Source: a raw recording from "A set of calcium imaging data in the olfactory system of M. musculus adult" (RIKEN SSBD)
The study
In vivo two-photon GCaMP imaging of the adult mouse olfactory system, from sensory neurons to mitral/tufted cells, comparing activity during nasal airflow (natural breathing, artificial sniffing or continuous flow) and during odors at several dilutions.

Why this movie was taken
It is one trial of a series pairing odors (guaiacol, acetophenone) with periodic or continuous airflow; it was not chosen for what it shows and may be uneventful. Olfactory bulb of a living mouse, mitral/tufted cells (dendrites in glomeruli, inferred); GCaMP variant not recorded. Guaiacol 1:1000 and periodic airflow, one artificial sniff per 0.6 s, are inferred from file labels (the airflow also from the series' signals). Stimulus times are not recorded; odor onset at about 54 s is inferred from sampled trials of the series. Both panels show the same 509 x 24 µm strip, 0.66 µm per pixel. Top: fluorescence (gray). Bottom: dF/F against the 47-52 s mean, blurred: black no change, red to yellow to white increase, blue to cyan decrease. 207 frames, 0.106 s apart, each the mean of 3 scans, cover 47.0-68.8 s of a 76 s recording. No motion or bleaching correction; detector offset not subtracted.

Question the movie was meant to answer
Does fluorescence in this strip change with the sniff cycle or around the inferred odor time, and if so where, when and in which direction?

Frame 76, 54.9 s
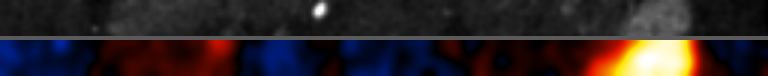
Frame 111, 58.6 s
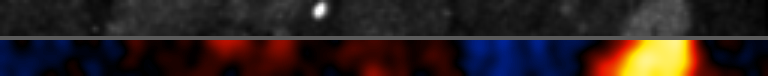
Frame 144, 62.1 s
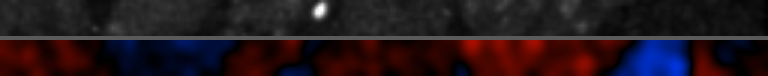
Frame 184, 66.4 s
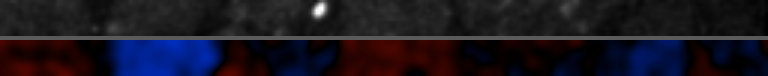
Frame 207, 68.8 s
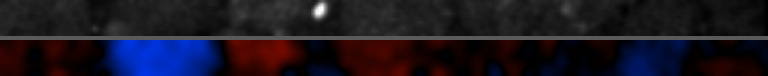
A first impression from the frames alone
After-suppression keeps deepening for about 3-5 s after odor excitation ends. Seen: the first glomerulus's sniff peaks fell from about 35% above the mean at 60.2 s to 16% at 60.9 s, just below the mean at 62.1 s and about -16% by 65.1 s. The far glomerulus crossed its mean near 61.0 s, was only mildly low at 61.3 s, was deepest around 63.7-64.4 s, then eased. Inference: adaptation or synaptic depression caused by the odor should be greatest at odor offset and then recover. A deficit that grows over several odor-free sniffs suggests a slowly building process, such as a slow potassium conductance, metabotropic (GABA-B-like) presynaptic inhibition or a second-messenger change in the sensory neurons. Odor residue masking adaptation that is already present is the main alternative. The prompt recovery of the neighbours and of pre-odor timing argues against much residue.

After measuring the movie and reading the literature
After-dip deepens, but a slow process is unproven
After guaiacol, two mouse olfactory glomeruli sink below their earlier level for 3-5 seconds in both trials, but one had already lost most of its sniff response at the first sniff measured, and in the other leftover excitation may account for some or most of the sinking.

First, what could not be tested: odor concentration, sensory-terminal signal and receptor block. Any cause named here is inferred, and all movies come from one strip.

Before odor, each artificial sniff raises calcium in several glomeruli. Guaiacol excites two, G1 and G2, which afterwards fall below their earlier level. The first reader saw this dip deepen for several seconds and inferred a slowly building inhibitory process.

The description holds in 2 of 2 periodic-airflow trials. In the main movie G1's sniff peaks drop from +0.31 at 60.9 s to -0.30 at 65.1 s, and G2's mean is lowest near 64 s. Neighbours keep their sniff responses, drift is negligible, and averaging or excerpting could not make such a trend.

For G2 the inference fails in 2 of 2 trials. Its sniff response is already 0.18 and 0.07 of normal at the first measured sniff after the last odor peak, stays near 0.2 for a few sniffs, then recovers. A full-size sniff injected onto a matching decay would have been recovered at about normal size, so the decay does not hide it. The later fall of the mean is mostly one exponential of about 0.3 s, plausibly calcium and indicator, with a few units of slower residual. G2 is near its floor, a caveat.

For G1 the cause is unresolved. With continuous airflow it keeps leftover excitation for about 5 s after odor and never dips, in 2 of 2 trials. Subtracting that tail leaves 69-74% of the final deficit already present at 0.9 s, in 4 of 4 trial pairings; without subtraction it is about 20%. But this assumes equal tails. Guaiacol adds only 23-31 units to G1 under periodic airflow against 105-109 under continuous airflow. If the tail shrinks in proportion, only 34-35% is present at 0.9 s and masking explains little. G1's sniff response also keeps falling, from about 0.72 to 0.45 of normal over two seconds, in both trials. I therefore rate masking as G1's main cause at even odds, with a real short build-up next.

Acetophenone trials show enlarged sniff responses in neighbours for 7 s after odor, consistent with residue but not proof for guaiacol.

The nearest opened paper reports slow return after odor offset and links suppressed calcium to reduced input (PMC8059884). The probable source paper was not available. What remains is a repeatable post-odor loss of airflow responses in two excited glomeruli but not in two neighbours: a modest case of known adaptation or inhibition, with G1's short build-up worth a direct odor measurement.

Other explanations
1. Slowly building suppression (potassium conductance, GABA-B, second messenger). G1: about 25% as main cause, plus about 20% as an equal share with masking. For: with the 0.25 tail scale most deepening remains; swing falls from about 0.72 to 0.45 over about 2 s in 2 of 2 trials. Against: about 45% of G1's final swing loss is present at 0.77 s and about 70% by 1.37 s; continuous-flow G1 shows no dip, 0 of 2. G2: about 15%; the reader's own refuting condition (deficit maximal at the first post-odor sniff) is met or nearly met in 2 of 2.
2. Floor or indicator nonlinearity: contributes to G2 (minimum 22-24 units in guaiacol, 16-17 in acetophenone); not a floor for G1 (36-38 against 20).
3. Motion, bleaching or excerpting as cause: under 5%.
The reader's argument that prompt neighbour recovery excludes residue is weak: other receptors may be less sensitive. Acetophenone neighbours N0 and N400 keep swings of 70-124 units for 7 s after odor (baseline 25-28), in 2 of 2 trials; this fits lingering odor but also sensitisation, and is a different odor at another dilution.

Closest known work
Nearest: PMC8059884 (passages opened), glutamate and calcium imaging on mitral/tufted dendrites. Same: some glomeruli show 'prolonged increases that returned slowly to baseline after odorant offset'; suppressed calcium usually follows reduced glutamate, with sensory-neuron adaptation offered as one cause; clearance from the epithelium is proposed for odor-specific differences in inhalation coupling. Left as new: the sniff-by-sniff loss of airflow responses after odor in excited but not neighbouring glomeruli; not in the passages read.
PMC4585128 (passages opened): habituation after 30 s odor, attributed to sensory neurons; tested with odor from 1 min on, recovery over minutes.
PMC6597857 (passages opened): artificial inhalation and clean-air responses; no post-odor test in the passages read.
PMC7378796 (passages opened): sniff-locking and mechanosensation; no post-odor build-up in the passages read.
PMC3578271 (passages opened): OFF and inhibited juxtaglomerular responses; not this.
PMC4463813 (search listing only): mitral after-hyperpolarization; not opened.

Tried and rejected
My first report put unmasking at about 75% for both glomeruli; the odor-increment comparison and tail scaling went against that for G1, so it is lowered to 50%. Its quoted G2 first-sniff value of 0.51 in trial 39 was a window still holding the odor decay; realigned to offset it is 0.07. Phase test for residue: G1 lag to N0 overlaps before, during and after odor (uninformative). Two-exponential fits to G2 unstable. Acetophenone unusable as control for G1 and G2. Motion, saturation and repeated frames rejected.
Processing: 3-scan averaging, display smoothing and gamma cannot create a multi-second trend; sniff averaging blurs only about 0.6 s. The excerpt ends at 68.8 s, so G1's recovery is not seen. The detector offset is not subtracted, so percentages are lower bounds in size, but swing ratios are unaffected.

